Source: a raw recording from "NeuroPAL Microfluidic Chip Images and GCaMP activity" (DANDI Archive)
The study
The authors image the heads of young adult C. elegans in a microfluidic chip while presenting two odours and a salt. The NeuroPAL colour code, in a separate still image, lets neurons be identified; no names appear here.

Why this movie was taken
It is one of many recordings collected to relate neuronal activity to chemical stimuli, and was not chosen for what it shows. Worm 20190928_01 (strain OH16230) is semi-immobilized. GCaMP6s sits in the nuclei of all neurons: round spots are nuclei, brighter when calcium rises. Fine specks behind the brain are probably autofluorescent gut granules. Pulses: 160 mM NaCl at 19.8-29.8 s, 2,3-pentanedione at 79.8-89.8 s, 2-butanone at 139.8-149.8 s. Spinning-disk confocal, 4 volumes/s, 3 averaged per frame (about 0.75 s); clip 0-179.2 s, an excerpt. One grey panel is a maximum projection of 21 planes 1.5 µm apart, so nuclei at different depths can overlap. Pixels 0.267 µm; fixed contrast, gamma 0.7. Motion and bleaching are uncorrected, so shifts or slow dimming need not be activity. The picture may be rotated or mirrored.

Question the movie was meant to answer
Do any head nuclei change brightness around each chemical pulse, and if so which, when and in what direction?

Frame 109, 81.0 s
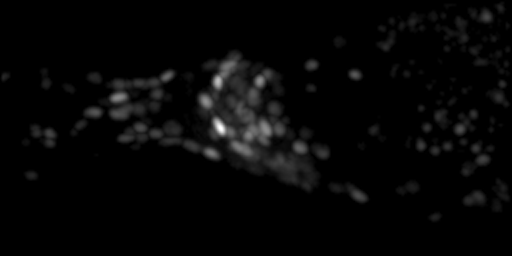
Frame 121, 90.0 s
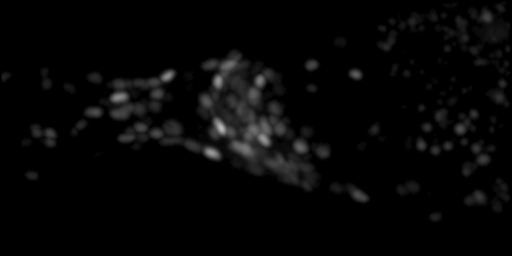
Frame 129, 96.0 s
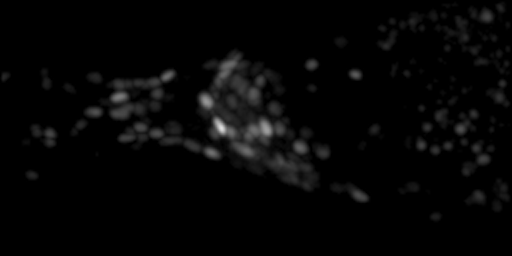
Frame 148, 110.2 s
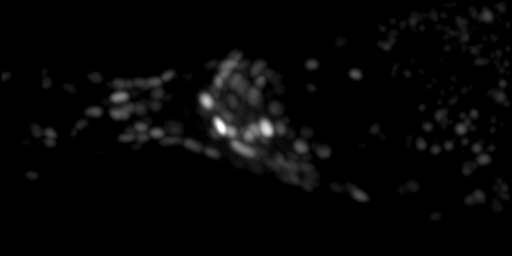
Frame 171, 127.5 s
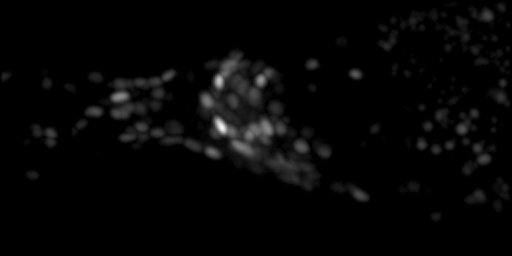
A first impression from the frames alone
A ring-gap nucleus rises for both odours, stays up for each pulse and ignores the command cycle. It rises about 1-2 s into the diketone and butanone pulses, about 2.5-3 fold, and falls within 2-3 s of their end. It stayed flat through unstimulated switches near 51 and 117-134 s. Its position is probably outside the main amphid sensory cluster, so a general odour signal may reach an anterior or ring-associated cell. It also rose from 30.7 s after salt removal, which would make it respond to attractive odour onset and salt offset alike, a possible shared-valence or flow-change signal.

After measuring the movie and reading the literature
Paired anterior head cells answer both odours
In four of six worms, a dim nucleus in front of the nerve ring (a left-right pair in the two worms where both sides could be seen) brightened about two- to six-fold during each of two odours and went dark soon after; which cell it is was not tested.

What is missing comes first: I had no NeuroPAL colour image, no buffer-to-buffer pulses, no mutants and no single planes. So the cell is unnamed and its cause untested.

What is seen is clear. In the main worm, a dim nucleus in the sparse zone ahead of the nerve ring rises 2.84-fold to 2,3-pentanedione and 2.85-fold to 2-butanone, is half up at 1.8 s, and is back at baseline 2-3 s after each pulse. The same measurement at 66 unstimulated times stays within 0.87-1.11. Neighbours, background, image shifts and saturation do not explain it. It follows the command cycle only weakly (r between -0.42 and 0.27), checked in this worm alone.

Both odours work in four of six worms. In two dorsoventral views, left and right nuclei rise 2.8-5.3-fold (pulse mean); in one worm with reversed order, a single very dim nucleus rises 3.6- and 4.2-fold. A fifth worm is convincing only for pentanedione, since its butanone rise starts at or before the valve and the image drifts 17 px. The sixth has no match. I chose matches from response maps, by position and response, which favours the count.

Several results go against a pure odour detector. One worm responds to salt on both sides (1.8-1.9x), another shows a two-sided rise at 4 s with no recorded pulse, and the main worm rises after salt ends (1.6x), which no other matched worm does. The reader's 'odour on equals salt off' idea is thus unsupported. Salt on gives nothing in four of five worms (0.75-1.16x), which makes flow alone unlikely but not impossible.

Could processing make it? Projection could merge two nuclei into the rim-like shape in the main worm, and the 0.75 s averaging blurs timing and hides whether this cell leads or follows others. Neither creates a rise locked to both pulses. The clip is an excerpt, so a stimulus or handling event just before 0 s is unknown.

The expected primary sensors are AWC and AWA, whose bodies lie behind this zone (established knowledge). A paired anterior neuron such as BAG or OLL is my guess. Glia or XXX remain possible; the size evidence is weak. The nearest paper opened, PMC9247319, shows amphid sheath glia answering an aversive odour. What is left as new is only this anterior pair's response to these two odours, and the unread source papers may already show it.

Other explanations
1) Flow, pressure or valve switching. For: no buffer pulses; other2 rises to salt; main rises at salt removal; other3 rises at about 4 s with no recorded pulse. Against: no salt-onset rise in 4 of 5 worms; response lasts for the pulse. 0.12 as full explanation; a mechanical part is not excluded. 2) Projection overlap: two small nuclei at different depths could mimic the rim in main and other5. Against: compact outline in main, pairs in two other orientations. 0.1 for the one-cell reading being wrong. 3) Motion, focus, bleaching. Against: main shifts <=2.6 px, stable neighbours, nulls. <0.03 in main; other5 butanone may be this. 4) Shared valence signal. For: salt-off rise in main. Against: not seen in the four other matched worms. 0.05. 5) Chance match by picking responders from maps. Against: two symmetric pairs. 0.15 for at least one mismatch. 6) Amphid sheath glia. For: paired, sometimes large, odour ON. Against: a touch wave took 13±1 s to reach the sheath soma (PMC4325002) against about 2-3 s here; another pan-neuronal promoter missed sheath and socket (PMC7081613). This strain's driver was not checked. 0.15.

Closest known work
Nearest opened: PMC9247319, amphid sheath glia calcium rises to aversive isoamyl alcohol (1:100) and to touch. Same: an odour ON rise in a paired head cell. Differs: known glial cell with a glial promoter and an aversive odour; here two nominally attractive odours and an unidentified cell. Left as new, if anything: an anterior pair answering both of these odours in 4 of 6 worms; identity missing. Others opened: PMC12675366, review, sheath glia sense aversive odorants; PMC4325002, sheath touch responses with 13 s soma delay; PMC8045692, 2-butanone assigned to AWC-ON and 2,3-pentanedione to AWC/AWA; PMC7081613, a pan-neuronal promoter labels XXX, GLR and gland cells but not sheath or socket; PMC12912725, NeuroPAL data with a 'glia' class removed from analysis; PMC8367385 and PMC11142724, no match for my search words. Not opened, search result only: PMC6894930, AIA integrates attractive odour input.

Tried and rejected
Salt-offset or shared valence: main only. Pure flow sensing: salt mostly silent, but other2 and the early other3 event speak against full odour specificity. Sag during the pulse as a general feature: in other5 pentanedione peaks late, at 8.7 s. Size as proof of a non-neuronal cell: 72nd-94th percentile; other6 size not measurable. Relay from visible amphid-region cells: some nuclei precede it for pentanedione in main (1.1 s), but no listed responder precedes it for butanone (earliest other 2.1 s), so order is unresolved at 0.75 s. Left-right correlation outside pulses: other3 0.87, but 0.07 after removing the first 15 s; other2 0.19, or 0.46 after 15 s, so the pair is not shown to be coupled outside stimuli. Far-right blob (495,32) recurs about every 30 s and merely coincides with the odours.

